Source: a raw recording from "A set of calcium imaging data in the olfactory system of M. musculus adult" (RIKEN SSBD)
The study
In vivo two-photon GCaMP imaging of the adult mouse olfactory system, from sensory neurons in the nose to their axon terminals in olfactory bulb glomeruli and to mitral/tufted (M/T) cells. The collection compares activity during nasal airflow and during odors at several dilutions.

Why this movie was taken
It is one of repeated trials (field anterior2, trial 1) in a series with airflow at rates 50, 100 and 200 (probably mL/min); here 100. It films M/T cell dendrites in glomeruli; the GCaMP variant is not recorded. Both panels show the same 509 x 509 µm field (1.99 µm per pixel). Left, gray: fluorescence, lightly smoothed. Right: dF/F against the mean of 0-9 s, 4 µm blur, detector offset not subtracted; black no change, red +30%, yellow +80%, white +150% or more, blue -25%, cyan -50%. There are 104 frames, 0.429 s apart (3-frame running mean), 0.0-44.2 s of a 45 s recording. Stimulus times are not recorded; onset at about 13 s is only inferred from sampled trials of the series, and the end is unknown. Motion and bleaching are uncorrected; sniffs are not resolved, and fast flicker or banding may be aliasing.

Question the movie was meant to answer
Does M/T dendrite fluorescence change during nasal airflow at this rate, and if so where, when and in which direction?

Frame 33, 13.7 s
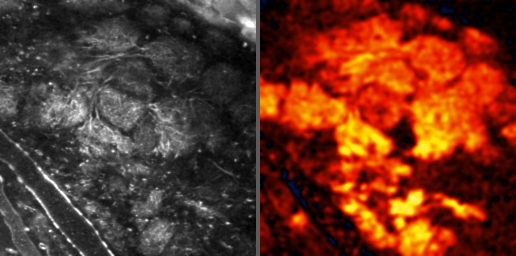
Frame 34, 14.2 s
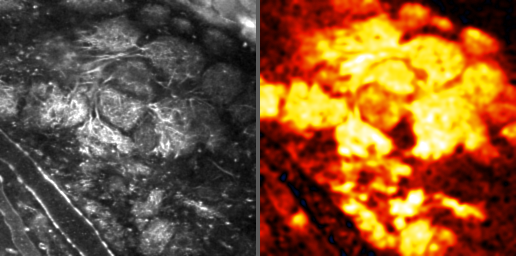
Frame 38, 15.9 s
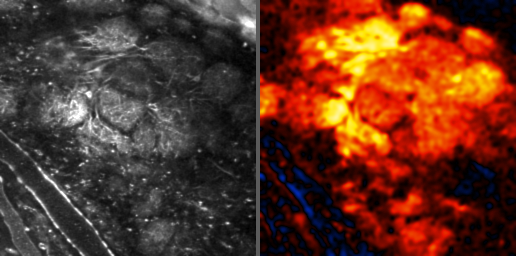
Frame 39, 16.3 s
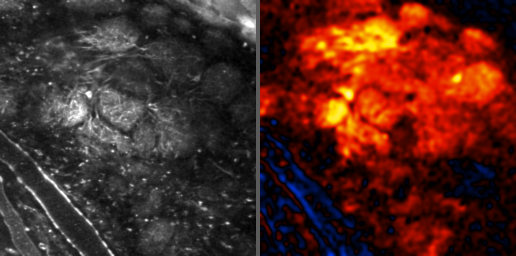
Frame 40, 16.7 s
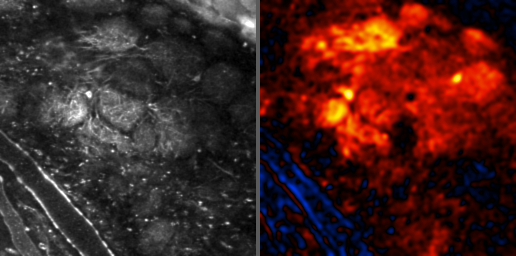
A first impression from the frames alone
A glomerulus between strong responders is delayed, briefly excited, then held below baseline. Frames: it stays near baseline at 13.7 s between strongly active neighbours, rises when they are already falling (about +32% at 15.0-15.4 s), and is a sharply bordered dip from 17.6 to 23.6 s. The notes report the same sequence in repeat trials. Knowledge: fast periglomerular and short-axon inhibition can delay or cancel sensory drive. Inference: early inhibition, brief escape and then lasting inhibition, or a late weak input followed by reduced spontaneous drive. The three-frame mean can blur the timing but cannot make one glomerulus lag neighbours on the same scan lines by about a second.

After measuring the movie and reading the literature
One bulb glomerulus fires late, then goes quiet
During nasal airflow in one imaged patch of mouse olfactory bulb, one small glomerulus lights up about 0.6 seconds later than its neighbours and then drops below its resting brightness for about seven to nine seconds, in all six trials examined, and its normal flicker nearly stops in four of them.

What could not be tested comes first. No movie of sensory terminals in this field, no no-airflow trial, z-stack or drug is available, so the cause is inferred. All six movies show one field and one glomerulus.

Nasal airflow makes most glomeruli in this field brighten together. One small glomerulus below the polygonal one does not keep step. In 6 of 6 movies it reaches half its peak 0.47-0.83 s (mean 0.64 s) after neighbours on the same scan lines, and among 1,252 row-matched disks the ten latest all overlap it. The 3-frame averaging blurs this but cannot create it: undoing it leaves about two frames of lag. Bright neighbours leak light into it, so I also followed the contrast of its own dendritic texture, which smooth leaked light cannot raise: -1±4% at frame 33 and +71±7% at frame 37.

It then falls below baseline in 6 of 6 movies, by 4-8% at frames 45-55. No spontaneous window of equal length (0 of 43 per movie) is as low, and none of 536 other bright disks is lower in all six movies. In 4 of 6 movies its flicker also falls below every spontaneous window; in 100_3 and 200_2 it does not. At flow 200 the dip is later and shallower, and deepest after neighbours have fallen. Deposited display movies were used, so absolute dF/F is uncertain, but the order of events does not depend on the offset.

A small local movement accompanies airflow. Vessel walls and one filament change over the same seconds, and the filament recovers along with the target. Their size ranks differently across flows from the dip, so focus shift is unlikely but not excluded.

The reader proposed early inhibition, an escape, then lasting inhibition. The early part is unproved: texture is flat rather than reduced, and in three movies the glomerulus was already low before onset. The lasting part is possible. It does not need ongoing neighbour activity, since in the single flow-50 trial neighbours are back at baseline and the dip is as deep; but their initial burst could have started it. Neighbours also undershoot after their own responses. Reduced or adapted drive fits at least as well, and published dual imaging found suppressed mitral/tufted signals nearly always with reduced glutamate (PMC8059884).

The nearest paper opened is PMC6597857: clean air can suppress single mitral/tufted cells within an inhalation. What remains is the repeated late burst and seconds-long dip of one glomerulus during airflow. The likely source paper could not be read and may already show it.

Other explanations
1. Early inhibition, escape, lasting inhibition (first reader). Early part came out unproved: fine gain at frame 33 is -1±4%; scatter-corrected traces are negative at frames 32-33 in all six movies (-2 to -12%), but depend on a fitted scatter coefficient, and in 100_1, 100_4 and 50_2 the target was already low before onset. 50_2 looks blue at frames 32-33. Lasting part possible: about 0.35 as main cause.
2. Scattered light. Explains the slight early rise and part of +44%; cannot brighten the target's own texture by 71% or make a negative dip. Below 0.05 as the whole account.
3. Focus shift, motion or vessel dilation. For: a filament at (212,167) loses 18-22% fine contrast over the same seconds and recovers with the target (r 0.42-0.78, frames 45-80); vessel walls change. Against: vessel-wall change is about -74, -20 and -87% at flows 100, 50, 200, but the target's fine dip is about -22, -30 and -11%; bulb edge changes by 1-5%, dim puncta by up to 13%; the filament falls while the target rises. No z-stack, so not excluded: about 0.08.
4. Scan order or running mean. Excluded for the delay (row-matched disks; undone mean). Below 0.02.

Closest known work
Nearest opened: PMC6597857 (passages). Same: M/T cells suppressed by inhaled clean air (21 of 231 superficial tufted, 2 of 89 mitral), varied latencies. Differs: single inhalations, single cells, no seconds-long dip of a glomerulus.
PMC8059884 (opened, passages): per-glomerulus glutamate; biphasic excitation and suppression in 3.5% and pure suppression in 7.2% of glomerulus-odor pairs. Differs: odors, no airflow series.
PMC11908152 (opened, passages): M/T glomeruli more suppressed as others are more excited. Differs: odor concentration; not seen here across flow.
PMC13116878 (opened, passages): ongoing glomerular activity, partly airflow-driven. Differs: basal maps.
PMC6367436 (opened, passages): sparse lateral inhibition. Differs: light and electrophysiology.
PMC5179112 (opened, passages): breath-evoked excitation, then inhibition. Differs: within a breath.
PMC3578271: abstract only.
Left as new: only the combination in one glomerulus, repeated over six airflow trials.

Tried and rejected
Whole-frame drift: at most 0.3 px. Running mean undone: about two frames of lag remain. Scattered light: texture gain and linear unmixing. Spontaneous troughs: 0 of 43 windows per movie reach the dip mean.
Went against the reading: flicker loss fails in 2 of 6 movies. The fine-texture dip is not unique: a spot near (74,92) and the filament near (212,167) fall as much or more, and in 200_2 15% of all disks, vessels included, are lower. Raw dip in single movies is undercut by 0-7 of 536 disks. Pre-onset troughs. Filament time course partly matches. Stimulus-locked early inhibition not established.
Positive control: strong neighbours give texture gains above +200%.

